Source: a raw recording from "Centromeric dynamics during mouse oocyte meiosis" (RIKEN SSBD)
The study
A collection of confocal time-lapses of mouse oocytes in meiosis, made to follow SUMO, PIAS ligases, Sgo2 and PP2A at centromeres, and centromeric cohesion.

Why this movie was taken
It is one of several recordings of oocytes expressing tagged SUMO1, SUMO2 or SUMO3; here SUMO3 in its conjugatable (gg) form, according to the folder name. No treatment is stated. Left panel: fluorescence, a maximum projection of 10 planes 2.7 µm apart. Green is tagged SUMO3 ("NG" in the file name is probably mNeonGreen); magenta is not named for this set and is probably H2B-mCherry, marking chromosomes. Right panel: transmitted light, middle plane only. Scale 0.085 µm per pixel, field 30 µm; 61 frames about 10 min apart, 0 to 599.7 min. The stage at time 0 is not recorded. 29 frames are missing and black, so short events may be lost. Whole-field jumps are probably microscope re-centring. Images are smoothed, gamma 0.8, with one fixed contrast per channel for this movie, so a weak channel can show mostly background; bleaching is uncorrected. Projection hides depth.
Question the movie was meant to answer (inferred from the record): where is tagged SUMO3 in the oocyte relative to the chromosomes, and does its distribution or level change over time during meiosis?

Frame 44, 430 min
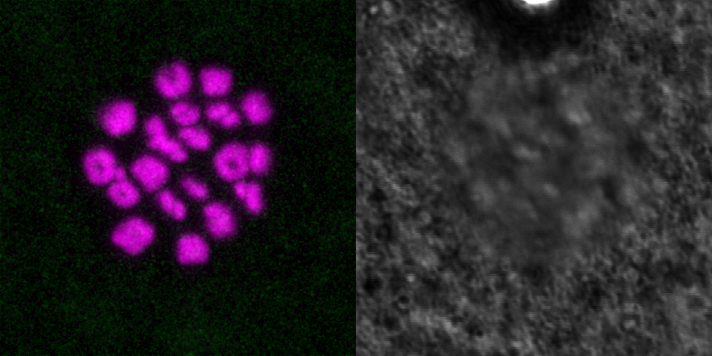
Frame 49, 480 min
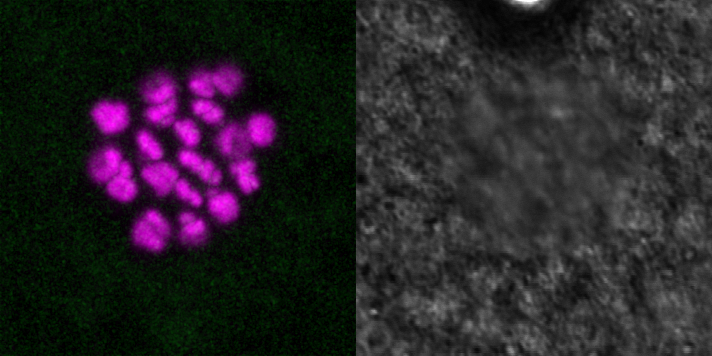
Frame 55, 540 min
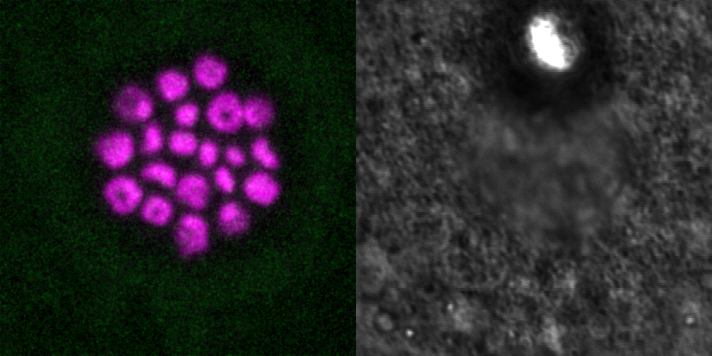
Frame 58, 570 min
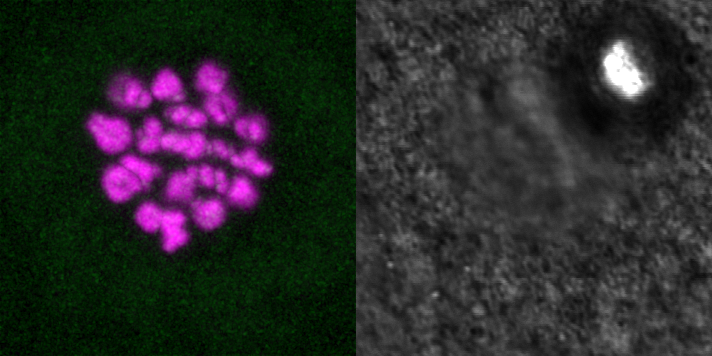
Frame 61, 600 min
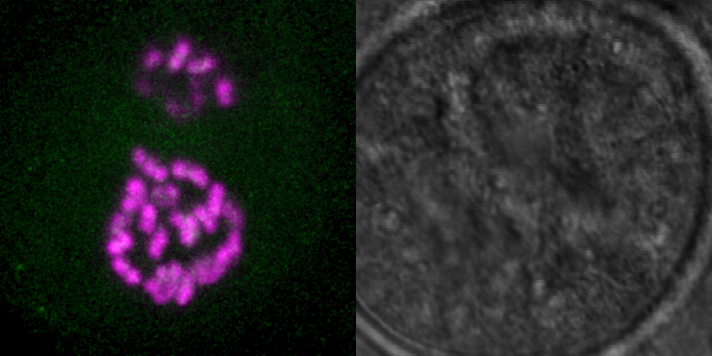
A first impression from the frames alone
SUMO3 returns to whole chromosomes in the hours before anaphase I, after about three hours without a detectable chromosomal pattern. Seen: no chromosomal SUMO3 structure is distinguishable from 180 to about 370 min. The signal then rises to about the cytoplasmic level by 460 min, 1.2 times it at 480 min and about 1.7 times it at 570 min, and it is still present on both groups at 600 min. The chromosome-to-cytoplasm ratio rises while the cytoplasm also brightens, so a uniform increase of free tagged SUMO3 does not explain it. The chromatin marker hardly changes, which argues against crosstalk. Inferred: conjugation or binding at chromosomes is switched on late, during congression and biorientation and before homologues part. Candidate causes are PIAS-type ligase activity, falling SUMO protease activity, or slow loading from a growing tagged pool. The notes report a similar late rise in other oocytes of the set.

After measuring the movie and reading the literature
SUMO3 returns to chromosomes before they separate
In 3 of 4 maturing mouse eggs, the fluorescently tagged small protein SUMO3 became brighter on whole chromosomes before the paired chromosomes separated, but in the egg first described this followed the growing supply of tagged protein so closely that a real change at the chromosomes cannot be shown there.

The decisive check goes against the first reader in this oocyte: once cytoplasmic SUMO3 is held constant, the main movie shows no significant further gain on chromosomes with time (partial r 0.17, p = 0.43). Enzyme and conjugation tests could not be run.

The brightening itself is real. Tagged SUMO3 fills the germinal vesicle, disperses at nuclear breakdown, and leaves a few bright remnants that are gone by about 180 min. For about three hours no pattern can be seen, although a faint excess persists and the display clips many dim pixels. The excess then rises from 1.2 ± 0.2 to 4.1 at 480 min and 14.9 at 570 min, and both groups are labelled at 600 min. Rotating the chromosome mask abolishes most of the match and H2B changes by under 10%, so chance overlap, focus and crosstalk do not explain it.

Cytoplasmic SUMO3 rises about fourfold in the same hours, with r = 0.97 against the chromosomal excess. Because the background offset is unknown, a rising ratio does not exclude loading of fixed sites from a larger pool.

The rise before separation is clear in 3 of 4 SUMO3 oocytes. Two of the four, L21 and L24, gain signal at matched cytoplasm: 2.0 against 0.85, and 9.3 against 4.2. L18 and L19 do not. L24 never loses chromosomal SUMO3; its foci give way to whole-chromosome label. L19 peaks just after separation and loses the signal while its cytoplasm brightens. SUMO2 L12 also peaks after separation; SUMO1 L3 rises a little before it. I infer a stage-linked gain contributing in some oocytes at about 55%, against about 35% for pool growth alone. Cause and chemistry are untested.

Projection, smoothing and clipping could hide dim early signal, and projection of compact masses could inflate the later peaks. They are unlikely to create the L18 rise, where separate bivalents brighten at steady H2B. About half the frames are missing, which blurs onset times but not the trend.

The nearest paper I opened, PMC11496499, already reports endogenous SUMO-2/3 on mouse oocyte chromosomes at pre-MI, MI and AI, with no gap. Only the live dip and graded return remain as new, and the unread source, probably Ding et al. 2018 (cited), may already plot them in Fig. 1E and S1D-E. A non-conjugatable SUMO3 series, aligned to anaphase and normalised to the pool, would decide.

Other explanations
1) Growing tagged pool loading sites of unchanged affinity (about 35% as the whole explanation; the preferred reading for L18 taken alone). For: r = 0.97; an unknown constant background makes chromosome/cytoplasm ratios rise even at fixed affinity; rise onset near 390-430 min of recording in L18, L21 and L24. Against: L21 and L24 at matched cytoplasm; the L19 fall.
2) Tighter packing, projection overlap or movement toward the objective (about 5% as sole cause). Against in L18: H2B changes by under 10% while excess rises about 12-fold, and separate bivalents at 540 min show it. Stronger for L21, L19, L12 and L3 once chromosomes form compact masses.
3) H2B crosstalk (under 2%). Against: same H2B level with display excess about 2 early and 20 late.
4) Spindle exclusion lowering the ring: adds contrast and exaggerates the ring-based values. Against as cause: L18 absolute core signal rises from about 10 to 43.
5) Redistribution from early foci: in L24 foci persist and give way to whole-chromosome label, so 'return after silence' is not universal.

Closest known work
Nearest: PMC11496499 (opened at passages). Endogenous SUMO-2/3 in mouse oocytes is nuclear at GV, on chromatin after GVBD, on chromosomes at pre-MI, MI and AI, and on arms at MII. Same: SUMO-2/3 on chromosomes at MI and AI. Differs: fixed stages, no dip reported, which suggests that the gap here may partly be a detection limit of a dim tag. Left as new: only the live dip and graded return of tagged SUMO3, in 3 of 4 oocytes, possibly already plotted in the unread source.
PMC12436617 (opened): cites Ding et al. 2018 for SUMO/PIAS in cohesin maintenance after anaphase I; no SUMO time course.
PMC8206635 (review, opened): SUMO2/3 at the centromeric region at MI and MII, citing Feitosa et al. 2018 (not opened).
PMC5222697 (opened): C. elegans, SUMO moves from chromosomal to a mid-bivalent ring at NEBD, largely conjugation-dependent through GEI-17/PIAS; cites Wang et al. 2010 for SUMO-2/3 on condensed chromatin in mouse oocytes.
PMC9194678 (opened): PML with SUMO around chromosomes during and after meiotic resumption; no timing of return.
PMC4616058 (opened): SENP3 knockdown lowers SUMO-2/3 conjugates without changing localisation.

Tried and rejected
Crosstalk, focus and bleaching: rejected in L18 on steady H2B. Chance overlap: rejected by rotated-mask null. The reader's argument that a rising ratio excludes pool growth: rejected. My earlier statement that SUMO1 L3 shows no comparable rise: narrowed, since its median excess rises from 0.6 to 2.4 before separation, with much spindle-wide signal. A common onset relative to anaphase: not supported; about 1.5-3 h before in L18, L21 and L24, near anaphase in L19, with missing frames. Centromeric localisation: not tested, no centromere marker. Late L12 values are distorted by a bright green body between the cells and were not used.

